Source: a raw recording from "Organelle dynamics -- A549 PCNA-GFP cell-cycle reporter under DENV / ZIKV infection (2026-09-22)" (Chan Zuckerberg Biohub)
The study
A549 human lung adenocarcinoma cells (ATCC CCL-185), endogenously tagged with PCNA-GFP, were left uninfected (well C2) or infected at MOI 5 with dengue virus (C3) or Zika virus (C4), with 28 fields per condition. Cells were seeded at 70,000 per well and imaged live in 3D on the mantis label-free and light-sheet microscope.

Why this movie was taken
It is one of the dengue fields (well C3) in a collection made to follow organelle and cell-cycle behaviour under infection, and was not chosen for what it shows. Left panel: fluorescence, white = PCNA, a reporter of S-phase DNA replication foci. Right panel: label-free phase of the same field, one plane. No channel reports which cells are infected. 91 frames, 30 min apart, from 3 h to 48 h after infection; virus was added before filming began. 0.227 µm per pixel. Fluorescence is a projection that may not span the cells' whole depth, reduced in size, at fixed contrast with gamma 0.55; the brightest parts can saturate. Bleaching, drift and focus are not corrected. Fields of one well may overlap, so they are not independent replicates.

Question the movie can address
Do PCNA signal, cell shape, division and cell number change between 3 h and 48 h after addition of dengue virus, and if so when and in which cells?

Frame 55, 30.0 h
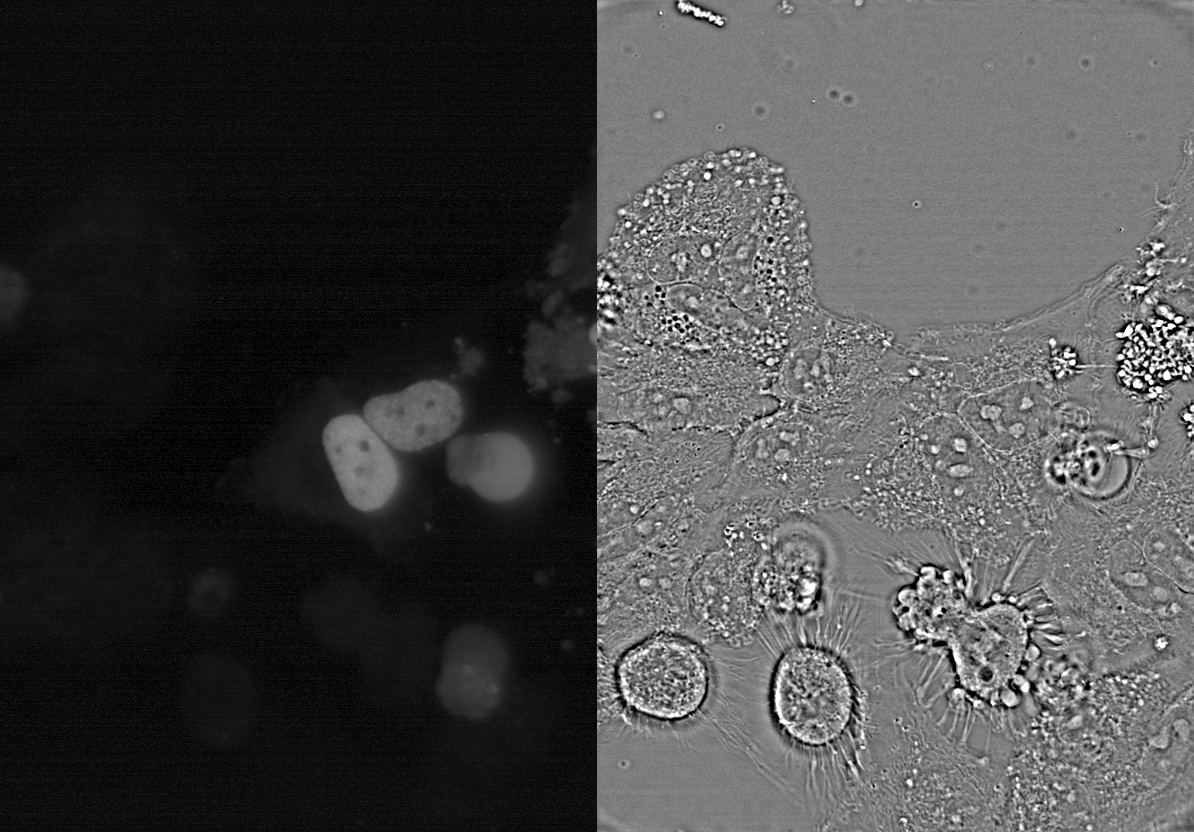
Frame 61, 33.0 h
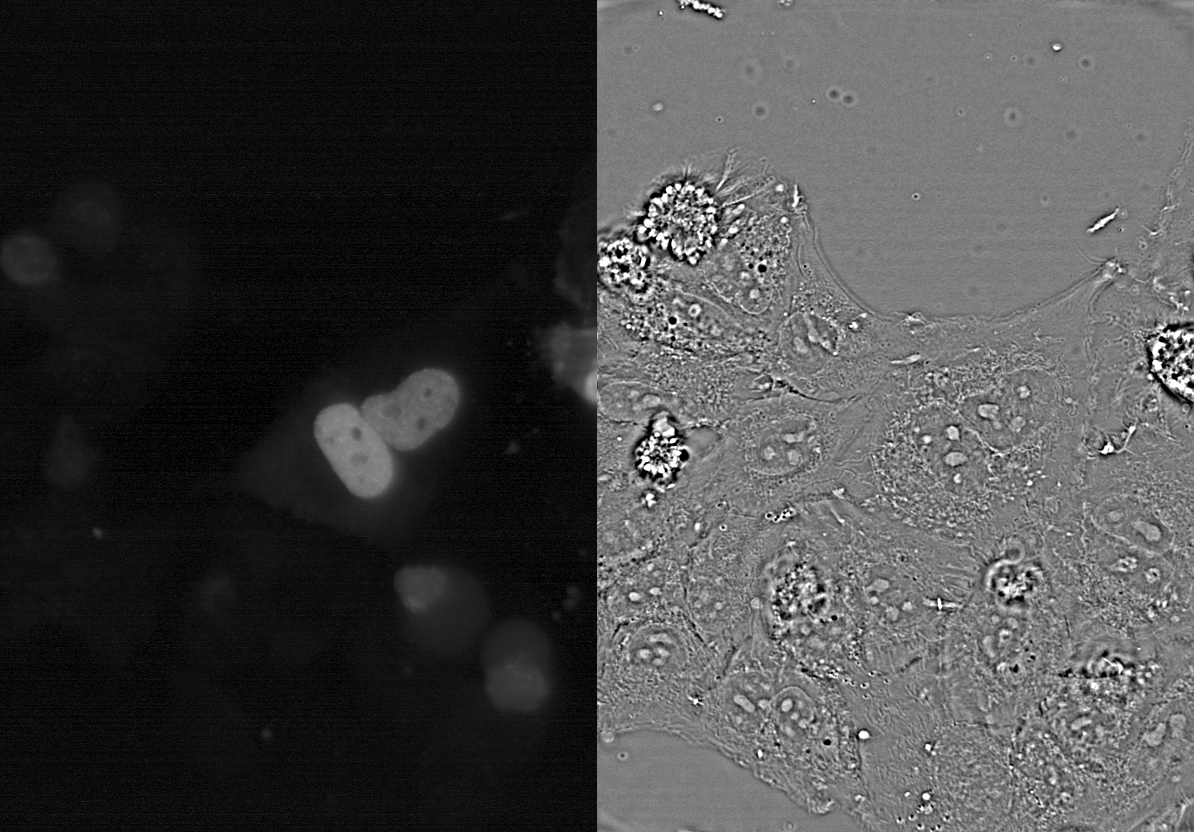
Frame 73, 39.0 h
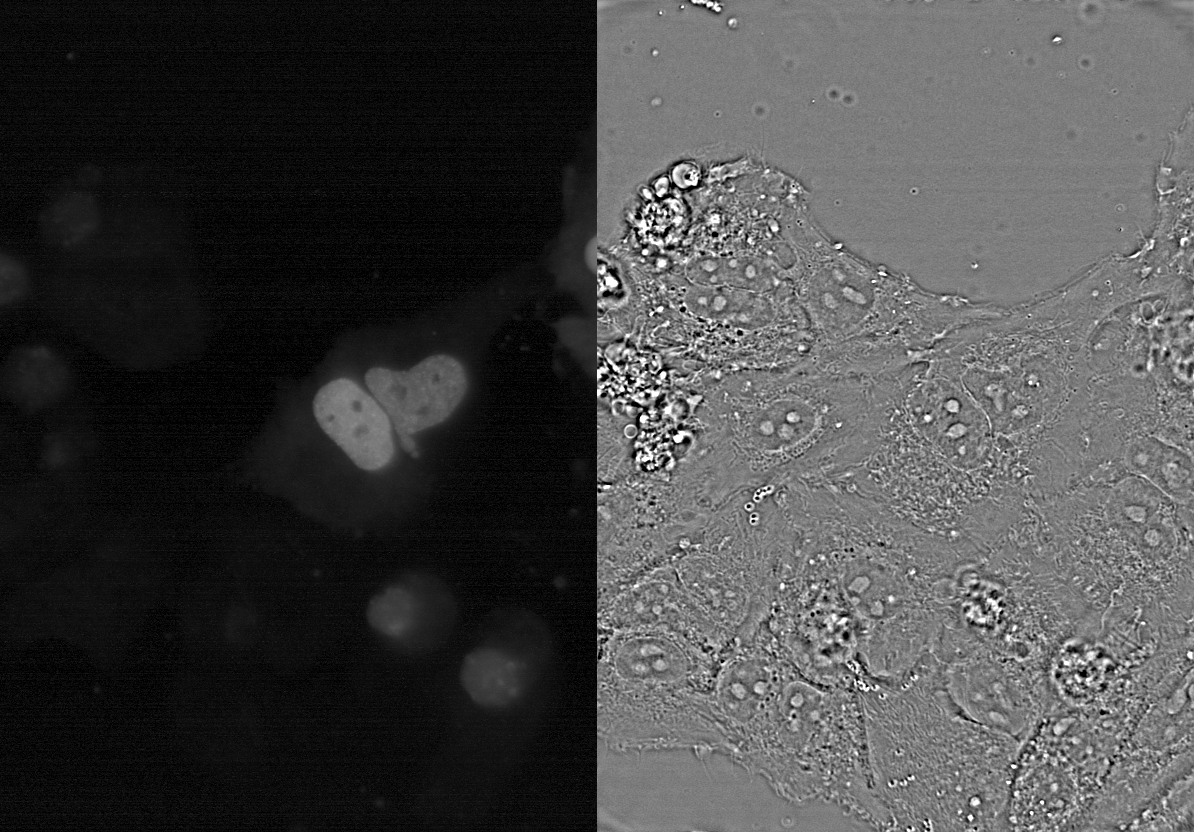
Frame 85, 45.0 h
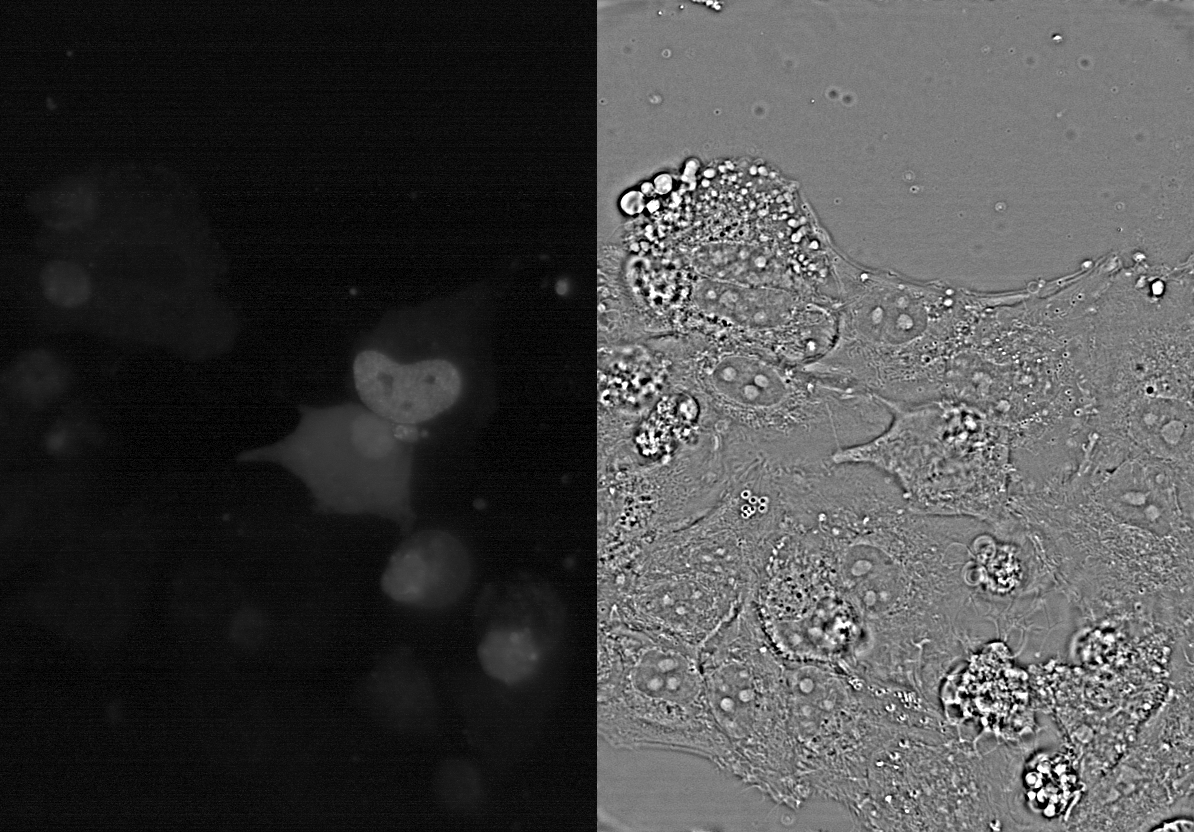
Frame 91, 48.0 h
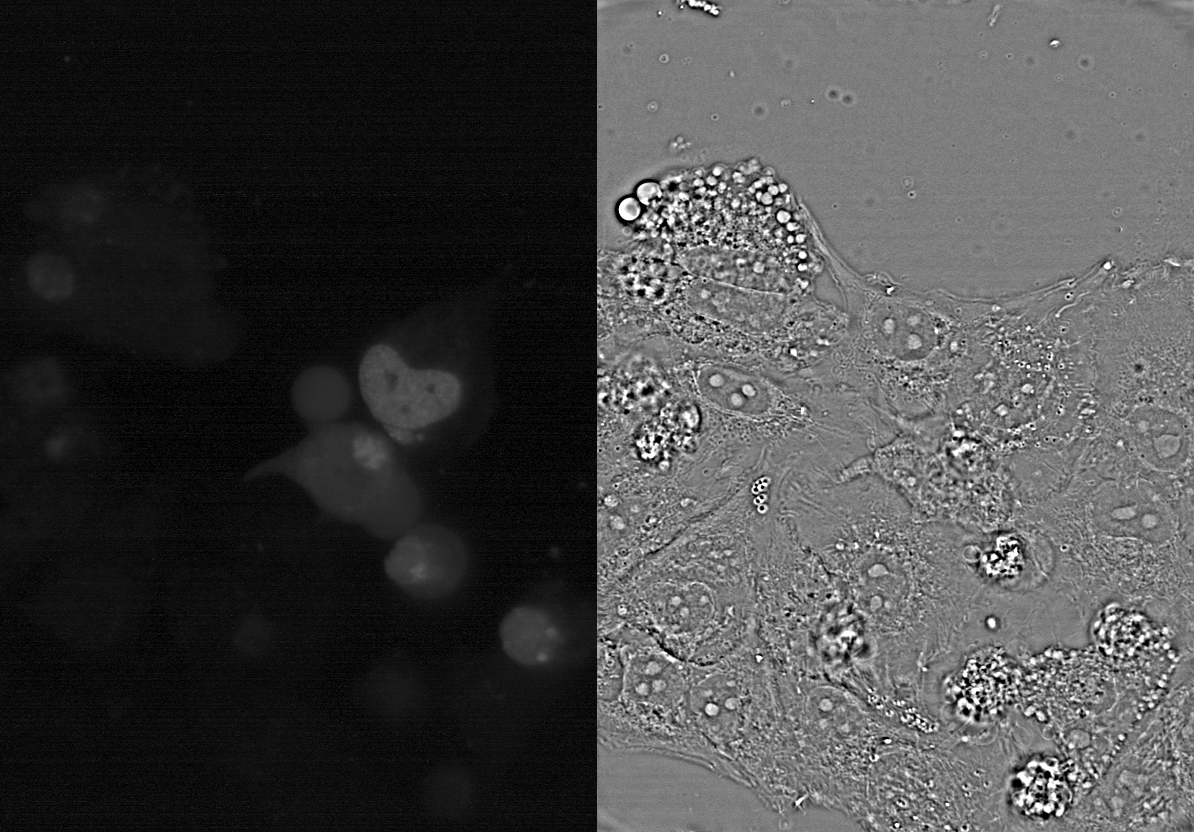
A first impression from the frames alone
The survivor's nuclear notch faces away from its partner, toward its own cytoplasm, so partner pressure alone does not explain it. Seen: a shallow concavity present by about 33-36 h deepens to a heart or kidney shape by 40 h and a sharper bend by 48 h. The notch is on the side opposite the partner nucleus, and it persists after the partner nucleus collapses from 42 h. Established: interphase nuclei often indent around the centrosome and Golgi region, and flavivirus infection builds perinuclear ER compartments with cytoskeletal rearrangement. Inference: a growing perinuclear compartment, possibly a viral replication zone, may indent this nucleus. Weakened lamina, or G2 arrest with a large flat nucleus, are alternatives. This revises the simpler idea of squeezing by the neighbour.

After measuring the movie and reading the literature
A nucleus becomes kidney-shaped; uninfected nuclei do too
In one cell of a dengue-exposed culture the nucleus slowly becomes heart-shaped while it lies against a neighbour's nucleus; the dent is beside the contact rather than opposite it, and a few virus-free nuclei become equally or more dented, one of them shortly before dividing.

Not testable here, and so said first: whether this cell is infected, what fills its notch, and what force made it. No ER, centrosome, lamin or viral marker is shown, and everything concerns one nucleus.

What is seen. Two neighbouring A549 cells, perhaps sisters (inferred), replicate DNA at about 13-20 h and do not divide again by 48 h. The dimmer nucleus gains a notch: 3.6 px deep at 27.5 h, 10-11 px (about 2.4 µm) by 38-40 h, and 10-12 px to 48 h although its partner collapses from about 42 h. Growth and persistence are confirmed.

The stated direction mostly is not. The notch lies about 90° from the partner until 38.5 h and averages 118° afterwards; it lies 66-102° from the contact normal. It is at the flank of an end that spreads along the partner. This leaves a role for contact open but does not prove one: most contact growth (41 to 54 px) is over by 31.5 h, while the notch doubles afterwards, and it survives the partner's collapse.

Is virus needed for such a notch? No. Of 91 hand-screened uninfected snapshots, 5 (4 nuclei, both movies) have a broad notch of at least this nucleus's relative depth, against 2 of 37 dengue snapshots, one of them this nucleus, and 3 of 18 Zika. My earlier 10/91 included narrow slits and is withdrawn. These counts show presence without virus, not equal frequency; the Zika fraction is higher, on few nuclei in one movie. One uninfected nucleus deepened from about 8-12 to 19 px at 30-40.5 h, then rounded up to divide. Also, the main nucleus was itself notched at 3-4 h and smoothed by 19-21 h; that notch was elsewhere on its edge and may be post-mitotic shape.

Phase shows granular cytoplasm in the notch, as along the adjoining rim. One plane could miss a compartment.

Could the data processing make it? The projection can hide depth: a tilted or folded nucleus would project as a notch, so the three-dimensional form is unknown. Gamma and fixed contrast do not change outline position enough to produce 10 px; saturation is absent late (maximum 93 at 48 h). No averaging over time occurs, and consecutive frames agree. Bleaching dims but does not notch.

Nearest opened work: density-linked, reversible nuclear infolding in uninfected epithelium (PMC13650492). Flaviviruses gather ER beside the nucleus (PMC10754076), but I found no report that this dents it. What remains new is one time course. Conclusion: probably an ordinary shape change (about 75%); a viral compartment holding the dent is about 7%.

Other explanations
(1) Viral replication compartment in the notch, about 8%. For: timing, notch opens on cytoplasm, flaviviruses gather ER beside the nucleus (PMC10754076); 3/18 Zika snapshots are notched. Against: notches exist without virus (5/91 snapshots); phase texture in the notch (SD 20-38) is within that of the adjoining upper rim (about 23-43), with no distinct body, and granular cytoplasm also fills the uninfected notch (by eye). Weak: one plane, no positive control. Not tested: infection of this cell, ER, viral protein. (2) Centrosome/Golgi indentation without virus: plausible, part of the ordinary class, no marker. (3) Lamina weakening or long arrest after S phase, possibly infection-induced, about 15%. For: foci at about 13-20 h, no mitosis by 48 h, area 5000-5500 px, a small PCNA-positive fragment from about 39 h. Against: the partner, also undivided, stays oval until it dies; a notched uninfected nucleus can still divide (1 followed). (4) Neighbour pressing directly into the dent: rejected by side position and persistence. (5) Imaging artefact, <2%: see full report.

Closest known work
Nearest opened: PMC13650492 (passages): nuclear wrinkles in uninfected epithelial cells increase with density, are reversible at low density and stabilise under sustained confinement. Same: dynamic infolding of the nuclear surface without virus. Differs: MCF10A/RPE1, lamin-stained wrinkles, not one outline notch; wrinkling varies strongly with cell type, and A549 was not matched in the search of the text. PMC10754076 (opened, passages): Zika concentrates ER in perinuclear compartments of 50-300 µm²; no nuclear indentation in the passages read. PMC9640912 (opened, passages): perinuclear ER signal rises in live dengue infection; none of the passages returned reports indented nuclei. PMC8699624 and PMC13517270 (opened, keyword search for kidney, indent, concave and the like: no match): Zika viroplasm/replication compartment organisation. PMC7290758, PMC5527285, PMC13761373 (search abstracts only): Golgi spreading round the nucleus by G2; actomyosin-driven dysmorphia; nuclear blebs. Left as new: only one time course of one such notch in a dengue-exposed well.

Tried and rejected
Segmentation of frames 39-49 (neighbour overlap) and many partner contours in a check failed; partner resegmented in a check. Lower-edge defects after 39 h come from the small fragment and were ignored. The first control count, 10/91, was not robust: removing slits under about 12 px gave 5/91. Hand-screening was not blinded, includes repeat nuclei, and control wells are denser late, so no rate claim is made. Phase search for dense material had no positive control. An earlier draft said no nucleus touches the uninfected example; many cells are PCNA-dark, so only PCNA-bright neighbours can be ruled out.

